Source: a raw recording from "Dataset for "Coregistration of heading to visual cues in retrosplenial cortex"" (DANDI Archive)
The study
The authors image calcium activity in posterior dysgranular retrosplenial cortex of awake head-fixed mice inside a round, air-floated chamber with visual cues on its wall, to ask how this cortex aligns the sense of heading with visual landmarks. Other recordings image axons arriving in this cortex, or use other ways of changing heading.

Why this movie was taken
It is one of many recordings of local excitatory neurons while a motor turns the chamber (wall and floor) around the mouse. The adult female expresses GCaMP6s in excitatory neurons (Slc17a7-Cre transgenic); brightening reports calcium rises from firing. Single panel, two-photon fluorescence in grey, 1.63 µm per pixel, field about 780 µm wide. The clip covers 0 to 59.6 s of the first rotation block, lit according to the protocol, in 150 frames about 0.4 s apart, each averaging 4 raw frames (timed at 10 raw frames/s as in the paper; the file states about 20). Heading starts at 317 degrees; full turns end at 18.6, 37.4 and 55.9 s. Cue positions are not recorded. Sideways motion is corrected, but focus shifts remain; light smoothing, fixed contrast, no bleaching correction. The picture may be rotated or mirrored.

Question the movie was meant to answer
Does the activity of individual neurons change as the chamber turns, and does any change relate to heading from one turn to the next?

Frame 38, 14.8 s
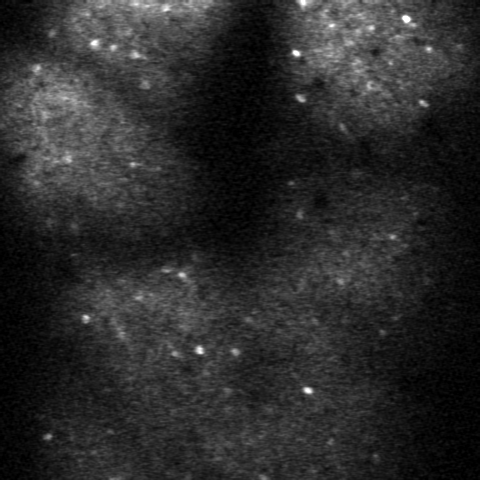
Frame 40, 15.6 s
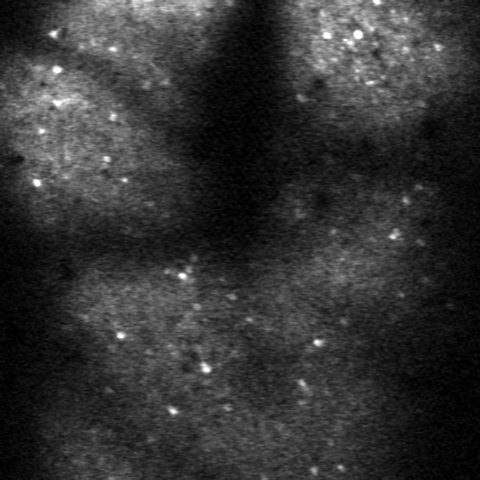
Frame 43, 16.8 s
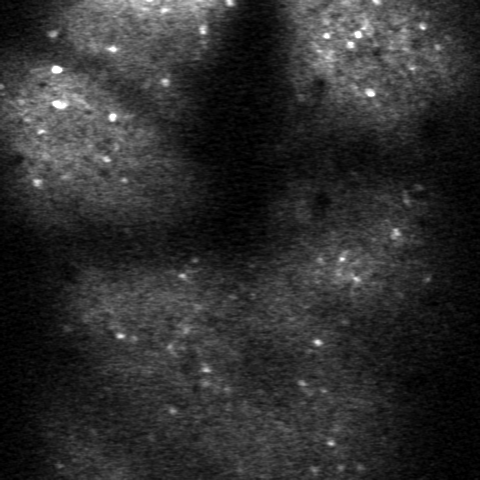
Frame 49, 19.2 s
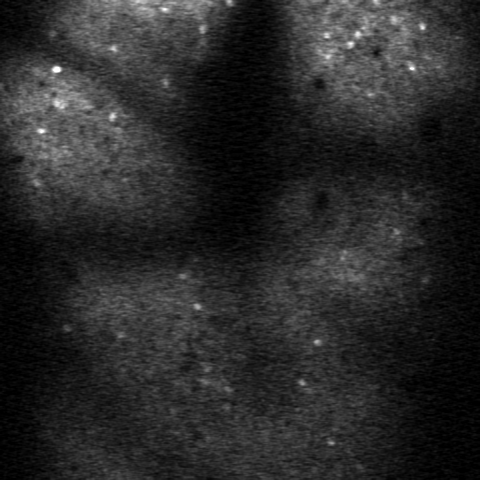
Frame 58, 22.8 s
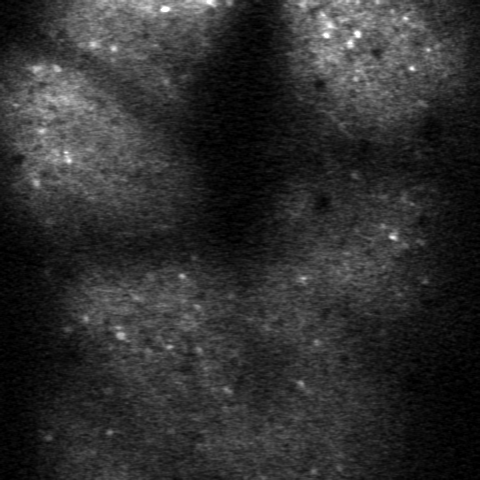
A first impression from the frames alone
A partly shared set of neurons is bright one to three seconds before several focus shifts. Seen: at 13.6, 35.6, 38.8, 45.6 and 50.8 s, each 0.8-2.6 s before a full shift, at least two of these separated neurons are visible, and at 13.6, 45.6 and 50.8 s most of them are. They are not the main set seen at the far point of the excursions. The notes describe several of them singly but do not link them to the approaching shift. Two inferences compete. The tissue may creep in depth before each jump, for example through changing muscle tone, which would be an intermediate third depth. Or some cells may fire before the mouse moves. The set is incomplete before 32.0 s, when only the deep left neuron is bright, and was not seen before 5.2 or 25.2 s. At 30.4 s the touching lower-tissue neurons look as they do at the resting depth, so the deep neuron's rise there is the best case for firing rather than drift. The compact cell is also on at 35.6 and 59.6 s while those neurons look resting, so one depth does not explain every case.

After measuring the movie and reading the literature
Focus creeps before each sudden brain shift
In one minute from one mouse, the imaged plane drifted slowly between sudden shifts in all 7 intervals measured, which can bring neurons at an in-between depth into view before a shift; firing that predicts the shift was not shown, though a weak version is not excluded.

What would settle this finding is not available: a z-stack, an inert second colour, or body video. What follows rests on one minute from one mouse, with eight shifts and four named cells.

The cells do look as described. The inner left neuron is clear only before the shifts; the deep left, compact right and one lower neuron are visible both before and at the far point. Three of four brighten before shifts more than time-shifted data predict, in 6 to 7 of 8 shifts; the lower neuron does so in only 3. They are not typical of the field: among 209 cells risers were no commoner than chance, and more cells dimmed. Two details were wrong: some of these cells were bright before the first shift, and the tissue was already creeping at 30.4 s.

I estimated relative depth from background texture with bright cells masked. The index climbs between shifts in 7 of 7 intervals, weakly in the three with the smallest rises, then lurches and snaps back. No rotated set of event times gave as large a climb (0 of 64), and measured sideways motion reproduces almost none of it. Neighbouring cells replace each other, as passing planes would make them. The creep is therefore well supported, but uncalibrated, and since all texture is GCaMP fluorescence, not wholly independent of calcium.

With depth removed, none of the four cells keeps a significant rise before shifts. All four residual means are nevertheless positive. An added rise of 15 grey levels was found in three of four cells and 30 in all four, so weak anticipatory firing, or firing tied to the creep, is not excluded. Depth alone does not make these cells bright: it explains 16–26% of their variance, and at 30.4 s the deep left neuron exceeded all 13 depth-matched frames. Firing contributes; a link to the coming shift was not shown.

Whether the tissue is approaching the next shift or recovering from the last is open, since the climb begins right after each snap and the two timing models rank differently depending on whether the last two seconds count.

Could processing have made this? Averaging four frames blurs the lurches but cannot create a climb of several seconds. Rigid correction leaves depth untouched and residual shifts under half a pixel. The display ceiling clips the compact cell. The minute chosen may be unusual: no other movie of five shows the rhythm, including two from this mouse.

Axial motion distorting activity in awake mice is known (PMC7318612). The source paper corrects X-Y only. What is left as new is a time course, with its cause untested.

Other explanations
1. Cells fire in anticipation of the movement (about 10%). For: deep left at 30.4 s is 145, above all 13 depth-matched frames (maximum 125), with a nearby reference cell steady; all four residual means are positive. Against: 0 of 4 significant after depth removal; at matched depth deep left averages 15 in the first cycle and 97 in the second. One event is firing, not anticipation. Firing tied to the creep itself cannot be separated without an independent depth measure.

2. The creep is recovery from the last shift, not approach to the next. Close to even as an account of the creep. For: it starts directly after the snap in 7 of 7 (positive early slope); excluding the last 2 s, time since the snap predicts the index better (cross-validated R2 0.26 against 0.16). Against: including the final second, time until the shift does better (0.44 against 0.22).

3. Slow calcium or neuropil change mimicking depth (about 5–10%). Against: cells masked, contrast normalised, dark-only curve the same, mean flat between shifts. Not fully excluded: all texture is GCaMP fluorescence.

4. Residual sideways motion. Excluded as the main cause at field scale. Patch-level correlations with the index reach 0.48, but far-minus-after displacements are at most 0.29 px.

5. Heading lock: far-point headings are spread (mean resultant 0.08, p about 0.95, n=8).

6. Display ceiling: the compact cell plateaus near 190, so its amplitude is unreliable.

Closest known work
PMC7318612 (opened, passages; nearest): in awake head-fixed mice, axial shifts of several microns change the intensity of small structures and distort apparent correlation with running; corrected with a vessel-labelled reference volume. Same: axial motion that can pass for activity. Differs: synaptic boutons, visual cortex, treadmill. Left as new: only the slow-creep, lurch, snap-back time course on a turning floor, which I did not find in the passages read.

PMC5327464 (opened, passages): hippocampal brain motion tightly linked to locomotion onset, median 1.8 µm in runs; no slow drift before onset in the passages read.

PMC7906988 (opened, passages): floating track; rigid and non-rigid registration, no axial analysis found.

PMC10082791 (opened, passages): source paper.

PMC8747496 (abstract only): attempted head movements in head-fixed mice; a lead only. Work linking brain motion to abdominal contraction is recalled from memory and was not found in this collection.

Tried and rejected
- Third-plane texture test: null (rank 0.37, low power).
- Field-wide pre-shift rise: absent; risers 10.5% against null 95th percentile 11.8%, more cells fell (36.8%). After depth removal 0.5% rose and 6.7% fell; population z -0.063 is inside the null edge of -0.065.
- Heading lock: none, n=8.
- Jump detector: reached threshold for 1 of 8 known shifts; discarded.
- Skewness of texture components: also significant in other movies for mixed reasons; not used.
- Lag: inner cell correlates best when 1.2 s ahead of depth (r 0.43), expected of a middle plane but also of anticipation; the other three within 0.4 s.
- Depth removal made prediction worse in two extra cells (R2 -0.08 and -0.32).
- A shift after 59.6 s: clip ends, not testable.
- Two runs gave no result (an error and an empty output) and were replaced by checks.

